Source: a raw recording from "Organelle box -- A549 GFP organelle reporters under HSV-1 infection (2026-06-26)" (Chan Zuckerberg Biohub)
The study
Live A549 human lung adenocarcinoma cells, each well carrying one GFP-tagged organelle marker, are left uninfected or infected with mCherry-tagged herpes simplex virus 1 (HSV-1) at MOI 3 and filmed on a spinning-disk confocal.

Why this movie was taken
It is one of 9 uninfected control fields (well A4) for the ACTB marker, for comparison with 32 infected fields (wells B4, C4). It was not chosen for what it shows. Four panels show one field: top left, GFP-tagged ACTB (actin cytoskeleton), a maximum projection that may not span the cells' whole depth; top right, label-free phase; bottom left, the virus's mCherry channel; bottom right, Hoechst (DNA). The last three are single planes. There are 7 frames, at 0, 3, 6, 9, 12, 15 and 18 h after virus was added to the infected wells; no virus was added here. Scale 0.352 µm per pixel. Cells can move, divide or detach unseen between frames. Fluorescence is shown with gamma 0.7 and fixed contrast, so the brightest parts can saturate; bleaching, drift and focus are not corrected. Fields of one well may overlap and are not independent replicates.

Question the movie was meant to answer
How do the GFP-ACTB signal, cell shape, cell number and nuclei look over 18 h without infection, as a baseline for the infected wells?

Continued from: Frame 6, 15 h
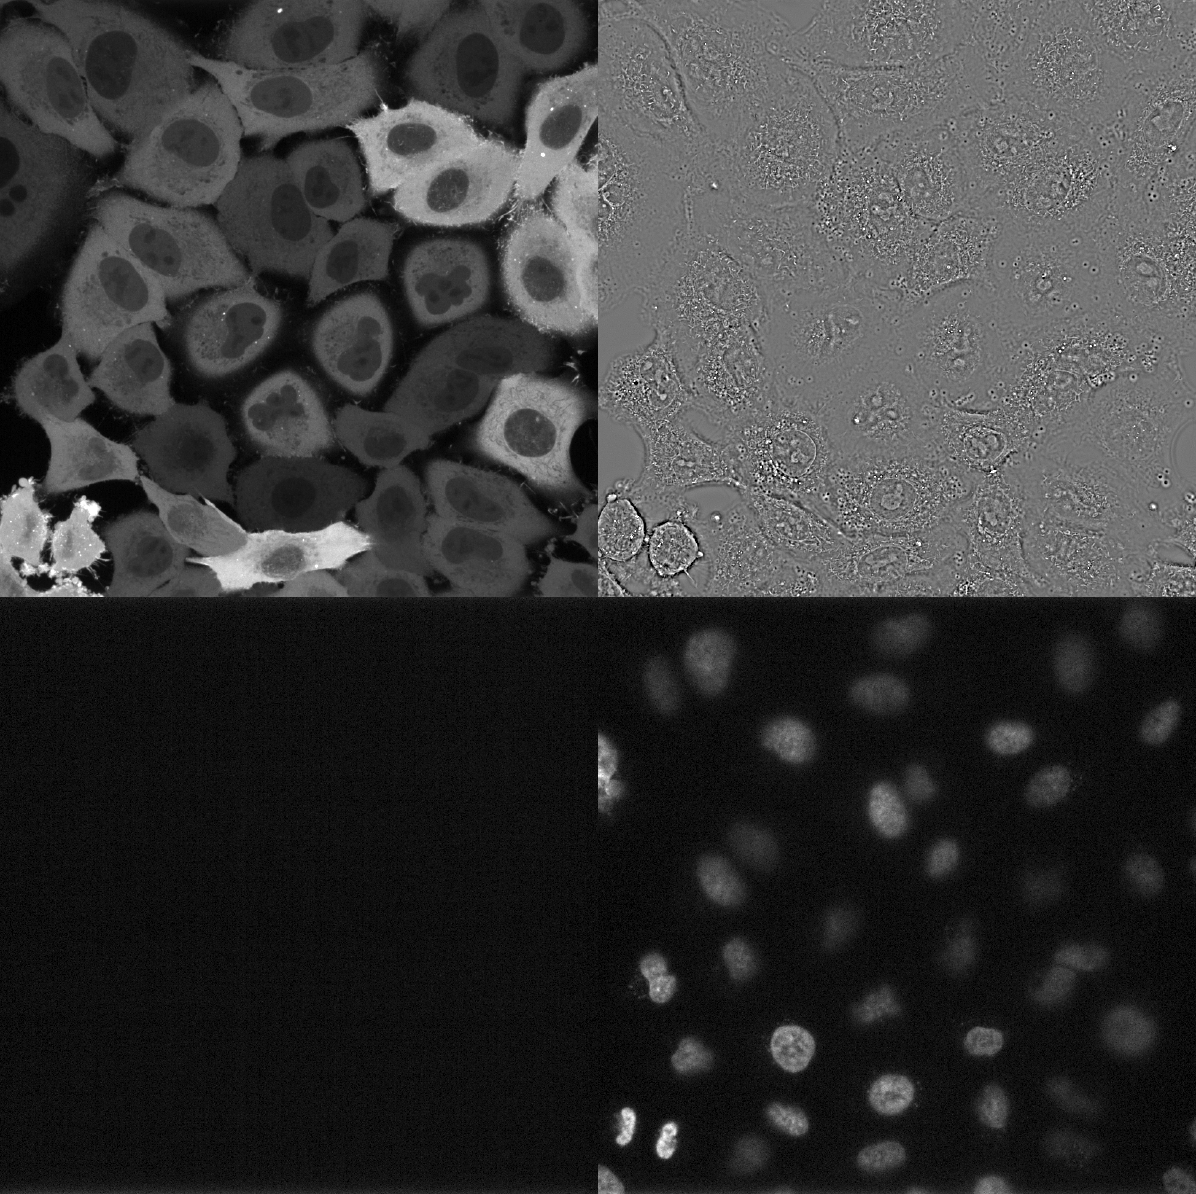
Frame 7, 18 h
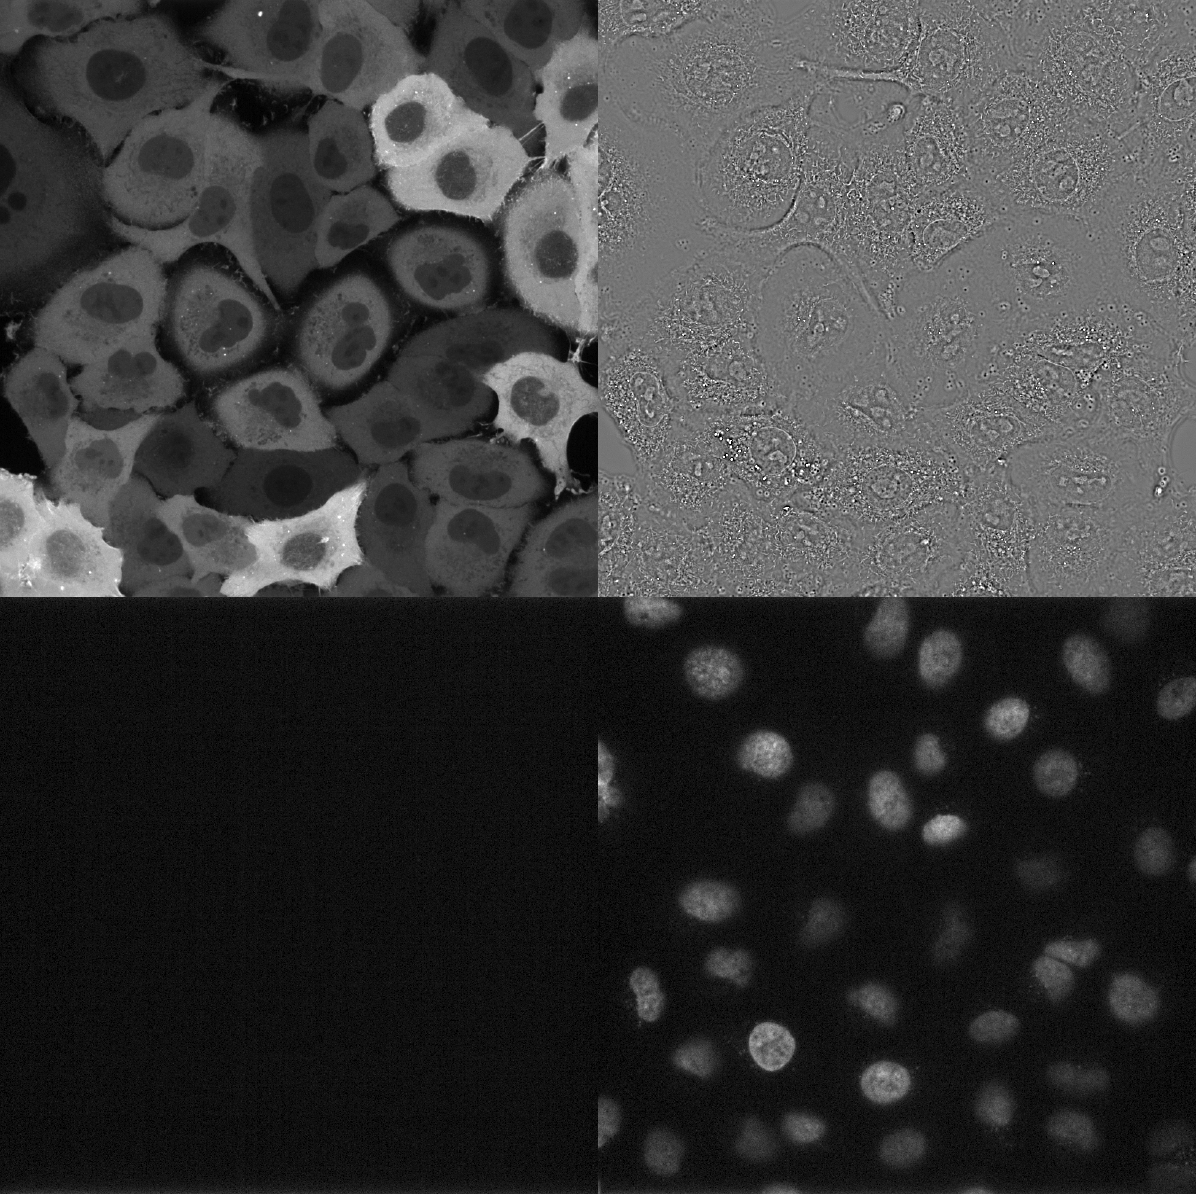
The uninfected cells end the series completing a division, migrating and changing shape. The very bright lower-left pair has re-spread into broad, joined cells with decondensed nuclei, and their blebs and fibres are largely gone. That supports late mitosis over apoptosis at 15 h. No cell is now visibly in mitosis. In the lower-right corner two closely apposed dim nuclei lie where one edge-cut nucleus was, so either entry or a further division is possible there.

Migration dominates this interval. One cell of the upper-left pair has probably moved about 23 µm up and right: a cell with a matching dim nucleus now sits there, with long pointed corners and concave edges between them. Such edges suggest contractile actomyosin pulling between adhesions, with the lower point perhaps a trailing tail. A cell near the top has shifted by about 25 µm and trails a long process, and the bright lower-right cell has narrowed into a tail while its round nucleus became notched.

The four central cells have broadened slightly, yet their nuclei remain lobed after 6 h, and a left-hand neighbour's nucleus is now two-lobed. Crowding, tails, transient rounding and nuclear lobing therefore all belong to the virus-free baseline.

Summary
A549 cells cycle, spread and migrate by remodelling actin, and these uninfected cells did all three for 18 h. At 0 h they formed loose groups with mostly diffuse GFP-ACTB, so much of the tagged actin was probably soluble. Cells entering mitosis rounded up on retraction fibres (0 and 3 h), condensed their chromosomes, then re-spread as matched pairs. Paired compact chromatin masses showed late mitosis directly at 9 and 15 h, and both pairs had decondensed nuclei and had re-spread one frame later. About nine more divisions probably fell between frames, inferred from paired cells of equal GFP-ACTB level and smaller nuclei.

Migration accompanied this proliferation: one long process shortened or was withdrawn (6 to 9 h), tails stretched behind displaced cells (12 h), and cells moved 20 to 25 µm and changed neighbours (18 h). The open gaps largely filled, through division, spreading and some entry from outside. Some interphase nuclei were notched or kidney-shaped from 0 h; lobing was most marked from 9 to 12 h onward, and some nuclei smoothed again.

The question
The movie answers this partly. Visible nuclei rose from roughly 26 at 0 h to about 43 at 18 h, counting those cut by the edge, but entry, exit and focus affect that number. Cell-covered area rose from about 40% to between 80 and 95%, depending on the threshold. GFP-ACTB stayed mainly cytoplasmic and varied strongly between cells; its field-median level around nuclei changed by less than about 10%, with no obvious shift into stress fibres. Rounding was transient and mostly mitotic (0, 3, 9, 15 h); one small rounded cell at 0 h showed no condensed chromosomes and had probably spread by 3 h. Most cells remained spread. Nuclei stayed mostly oval, with some notching at 0 h and marked lobing in one group later. The mCherry channel showed only a debris-like streak at 6 h. Two other control fields of this well also filled in, with irregular nuclei and no mCherry rise; one infected field instead had many rounded cells from 6 h, persistent gaps and rim-like DNA by 12 h. One field at 3 h intervals cannot give division rates, speeds or well-to-well variation.

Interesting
1. Four central cells, the daughters of two cells with mildly notched nuclei at 0 and 3 h, kept more strongly lobed nuclei from 12 to 18 h, at least 9 h after the later of the two divisions was complete. Slow post-mitotic reassembly alone is therefore a weak explanation; organelle pressure, a weak lamina or a cytoskeletal cage remain possible. In A549 cells induced by TGFβ, nuclear dysmorphia depends on vimentin (PMC11647624). The shapes are clear; the cause is unknown. Faster three-dimensional imaging with lamin, vimentin and Golgi or centrosome markers, and lineage tracking, would separate these.

2. The brightest GFP-ACTB cells carry the most conspicuous edge projections and knobs, yet still divide. Tag overexpression might promote protrusion, or brightness might simply reveal it. I am moderately sure of the association, not the cause. Phalloidin staining of untagged cells and cells sorted by GFP level would test it.

3. One cell at the left edge appears to keep multilobed DNA in every frame; the round dark compartments in its GFP-ACTB coincide with DNA where both are in view, so they are nuclear lobes or micronuclei. Its GFP-ACTB fell by about half while the field median held steady, perhaps because it spread thinner. It may be a multinucleate or polyploid survivor of failed mitosis. Confidence is low because the edge cuts it and its identity between frames is assumed. Wider fields with DNA-content measurement and lamin staining, plus a caspase reporter to exclude slow death, would help.

